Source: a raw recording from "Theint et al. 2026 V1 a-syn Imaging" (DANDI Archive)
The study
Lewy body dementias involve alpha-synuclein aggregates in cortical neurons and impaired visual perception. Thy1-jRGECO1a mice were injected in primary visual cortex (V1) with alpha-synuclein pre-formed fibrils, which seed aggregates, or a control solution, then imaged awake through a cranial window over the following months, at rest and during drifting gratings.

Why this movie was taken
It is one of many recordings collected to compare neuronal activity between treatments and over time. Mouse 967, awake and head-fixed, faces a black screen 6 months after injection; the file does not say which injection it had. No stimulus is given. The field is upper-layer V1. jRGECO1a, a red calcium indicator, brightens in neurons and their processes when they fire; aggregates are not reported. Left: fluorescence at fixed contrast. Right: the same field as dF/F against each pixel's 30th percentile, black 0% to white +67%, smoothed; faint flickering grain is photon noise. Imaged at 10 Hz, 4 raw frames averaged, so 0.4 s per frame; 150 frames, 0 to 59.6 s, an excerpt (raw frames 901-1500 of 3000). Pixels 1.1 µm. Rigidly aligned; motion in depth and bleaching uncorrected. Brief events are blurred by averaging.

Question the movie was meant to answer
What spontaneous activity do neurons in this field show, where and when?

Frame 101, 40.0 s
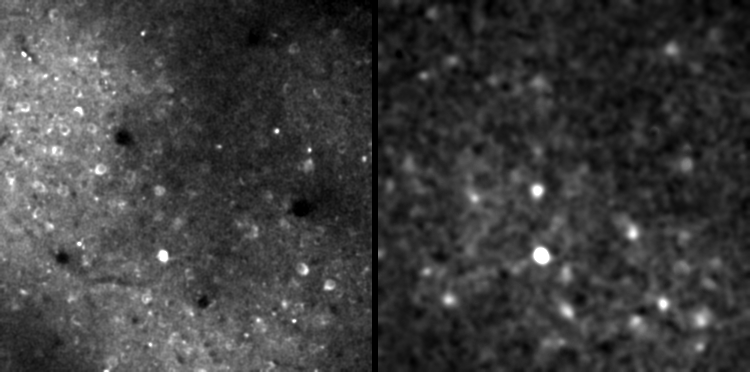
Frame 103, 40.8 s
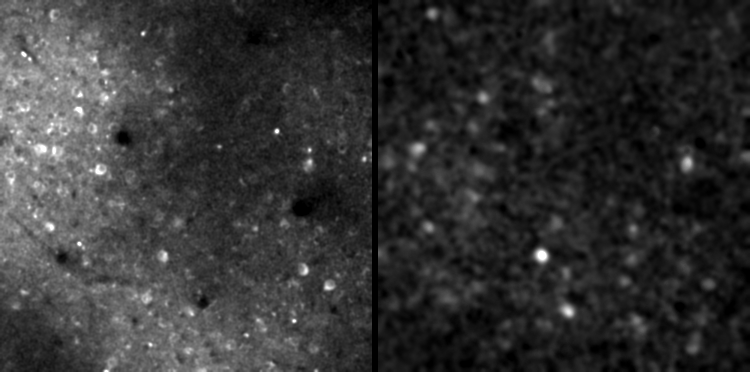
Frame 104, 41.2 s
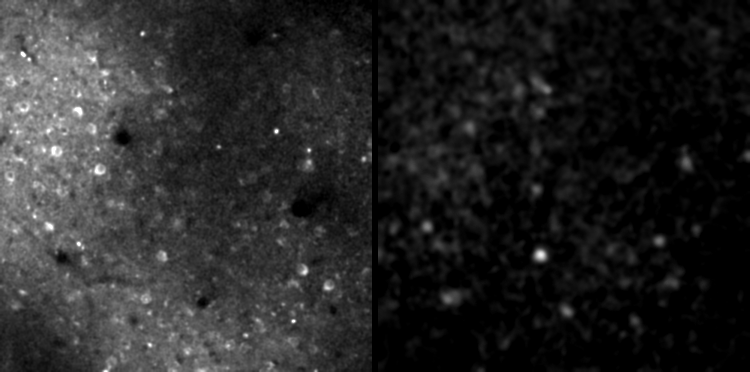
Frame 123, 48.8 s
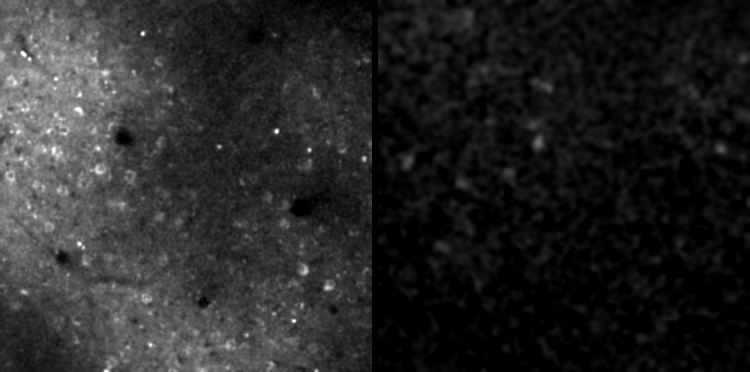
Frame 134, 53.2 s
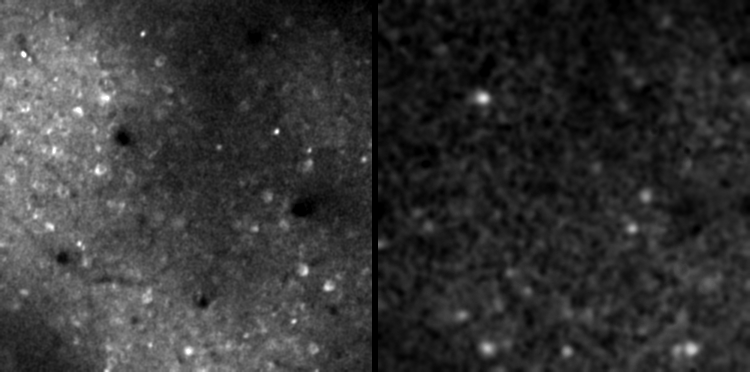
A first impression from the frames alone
The same small group of neurons reactivates about 17 s after its first bout. Seen: the sources raised at 38.8 s (lead neuron, compact source, both members of the adjacent pair, lower dense-tissue cell) reappear at the same positions at 56.0 s, and most are there again at 57.6 s. The neuron above the lead joins in both bouts. At 40.8-42.4 s and 59.6 s only subsets are raised. The notes describe these cells separately and link only the lead and the neuron above it. Inference: this may be a recurring spontaneous ensemble with shared or recurrent input. Other work in mouse V1 has described ensembles that recur without stimulation. Here the membership looks specific: the 18.4-20.8 s cluster includes the adjacent pair but not the lead neuron or the compact source. Chance overlap among frequently active cells is the main alternative, and the two bouts were picked by eye.

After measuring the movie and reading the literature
Scattered V1 cells fire together twice, 17 s apart
In one minute from a resting mouse, 9 of 178 bright spots (cells or cell parts) scattered across the visual cortex field were active together for about five seconds and again about 17 seconds later, more overlap than chance gives, although roughly half of the spots active in each bout were not shared and the cause is untested.

The first reader noticed that cells lit at 38.8 s appeared again at 56 s. This is real but partial. By one rule, 9 of 178 sources are active in both bouts, out of 16 active in the first and 22 in the second. What drives them could not be tested: the clip has no record of running, face or pupil, and only two bouts.

Three of the six named sources form a clear core. The lead neuron more than doubles its brightness in frames 97-110 and 140-150 and is above threshold in none of the 122 other frames; the compact spot and the lower dense-tissue cell are in 1-2 of 122. The other three, the neuron above the lead and the adjacent pair, are also active elsewhere. Six further sources, which the reader did not list, complete the nine.

Chance is a poor explanation. A group chosen only from the first bout, without the lead, scores seven times higher in the second than in any window before frame 92. A blind search picked the same two epochs, sharing 11 of 26 sources, where shuffles preserving each cell's rate and each epoch's population count expect four. One coarser comparison did not single them out.

The excerpt and processing matter. Averaging four frames hides fine timing but cannot create two matching bouts. The excerpt cuts off the second bout and limits us to two. Rigid alignment leaves depth motion, and the masked field also looks alike in both bouts, even in its least active pixels. Yet shifts are below a tenth of a pixel, sharpness is ordinary, static structures change no more than in controls, and frames with real motion do not resemble either bout. Depth motion could still help the weaker members.

My reading, an inference at about 58%, is that the mouse entered the same behavioural or arousal state twice. Onsets are abrupt, members are scattered, and event counts rise to about 14 per frame from 5-8. Against it, image jitter gives no sign of movement and overall brightness hardly changes. A self-generated ensemble is the main rival.

Recurrence beat shuffles in 2 of 5 other movies, one only marginally. Whether the same cells regroup on other days is untested, and the injection is unknown, so nothing here bears on alpha-synuclein.

The source paper could not be opened. Recurring spontaneous ensembles in awake mouse V1, with locomotion-linked cells, are already published (PMC8376248). What remains is one more example of a known phenomenon.

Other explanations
1) Internally generated recurring ensemble (about 28%): fits specific membership and absence of a movement sign. Against: low within-bout synchrony for some pairs. Not separable from 1 state with two bouts.
2) Common focal plane or tissue position entered twice (about 8%): the similar masked field is what a depth change could also give, and bout B's mean shift lies just outside rest windows (dy -0.058 vs -0.027 to 0.047 px). Even the least active pixel quartile correlates 0.37 between bouts, which activity alone need not explain. Against: shift, gain and blur explain 5%; 12 static structures change by 4% / 2.5%, as in control windows of 2-4% (their A-B r of 0.26 is uninformative at n=12); motion frames do not resemble the bouts; sharpness 0.105 / 0.104 lies within rest 0.100-0.109; the lead is in focus at rest. No depth record exists, so weaker members are not cleared.
3) Chance overlap of active cells (about 4%): expected 3.95 shared vs 11 found. It remains good for the pair and the neuron above.
4) Processes of one neuron counted repeatedly (about 2%): distances and timing argue against; the compact spot may be a process.

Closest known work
Nearest: PMC8376248 (opened in passages). Layer 2/3 V1 ensembles recur in spontaneous activity of awake mice and about half persist for weeks; some cells correlate with locomotion. Same: scattered co-active V1 cells recurring without changing stimulus. Differs: many repeats, GCaMP6, running measured. Left as new: only this example in jRGECO1a, with two bouts; no new principle.
PMC11015011 (opened in passages): V1 ensembles have activated and inactivated members; stimulus-defined. We found no convincing silenced set.
PMC5030095 (opened in passages): locomotion in darkness; excitatory V1 cells largely non-responsive, which fits only a minority switching on but also weakens a running account.
PMC11888233 (opened in passages): states that running speed drives V1 even in the dark; measures pair correlations in darkness.
PMC8643497 (opened in passages): fibril-seeded mice, somatosensory cortex; whisking-linked correlation rises, none at rest. Differs: striatal seeding, S1; our mouse's injection is unknown.
PMC7318612 (abstract only): axial motion accompanies behaviour in awake imaging; the artefact rival.

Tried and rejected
A complementary group silent in both bouts: 37 of 56 busy sources vs 16 expected by shuffle, but ordinary window pairs at the same lag reach 33 vs 35, and 0 of 37 silent cells sits below its own 10th percentile in both; rejected.
Spatially compact group: 182 vs 195 px random; rejected.
Focal-plane or shift artefact: not supported, not fully excluded.
Movement sign from image jitter: none found; small movements could be hidden by alignment and 4-frame averaging.
Pair as core: the first ROI snapped to neighbours; relocated in a check, weak and non-specific.
Coarse whole-population matrix: did not pick A-B; the 11-frame baseline-corrected version did (0.70 vs best other 0.50).
Same cells in another session: fields differ by eye.

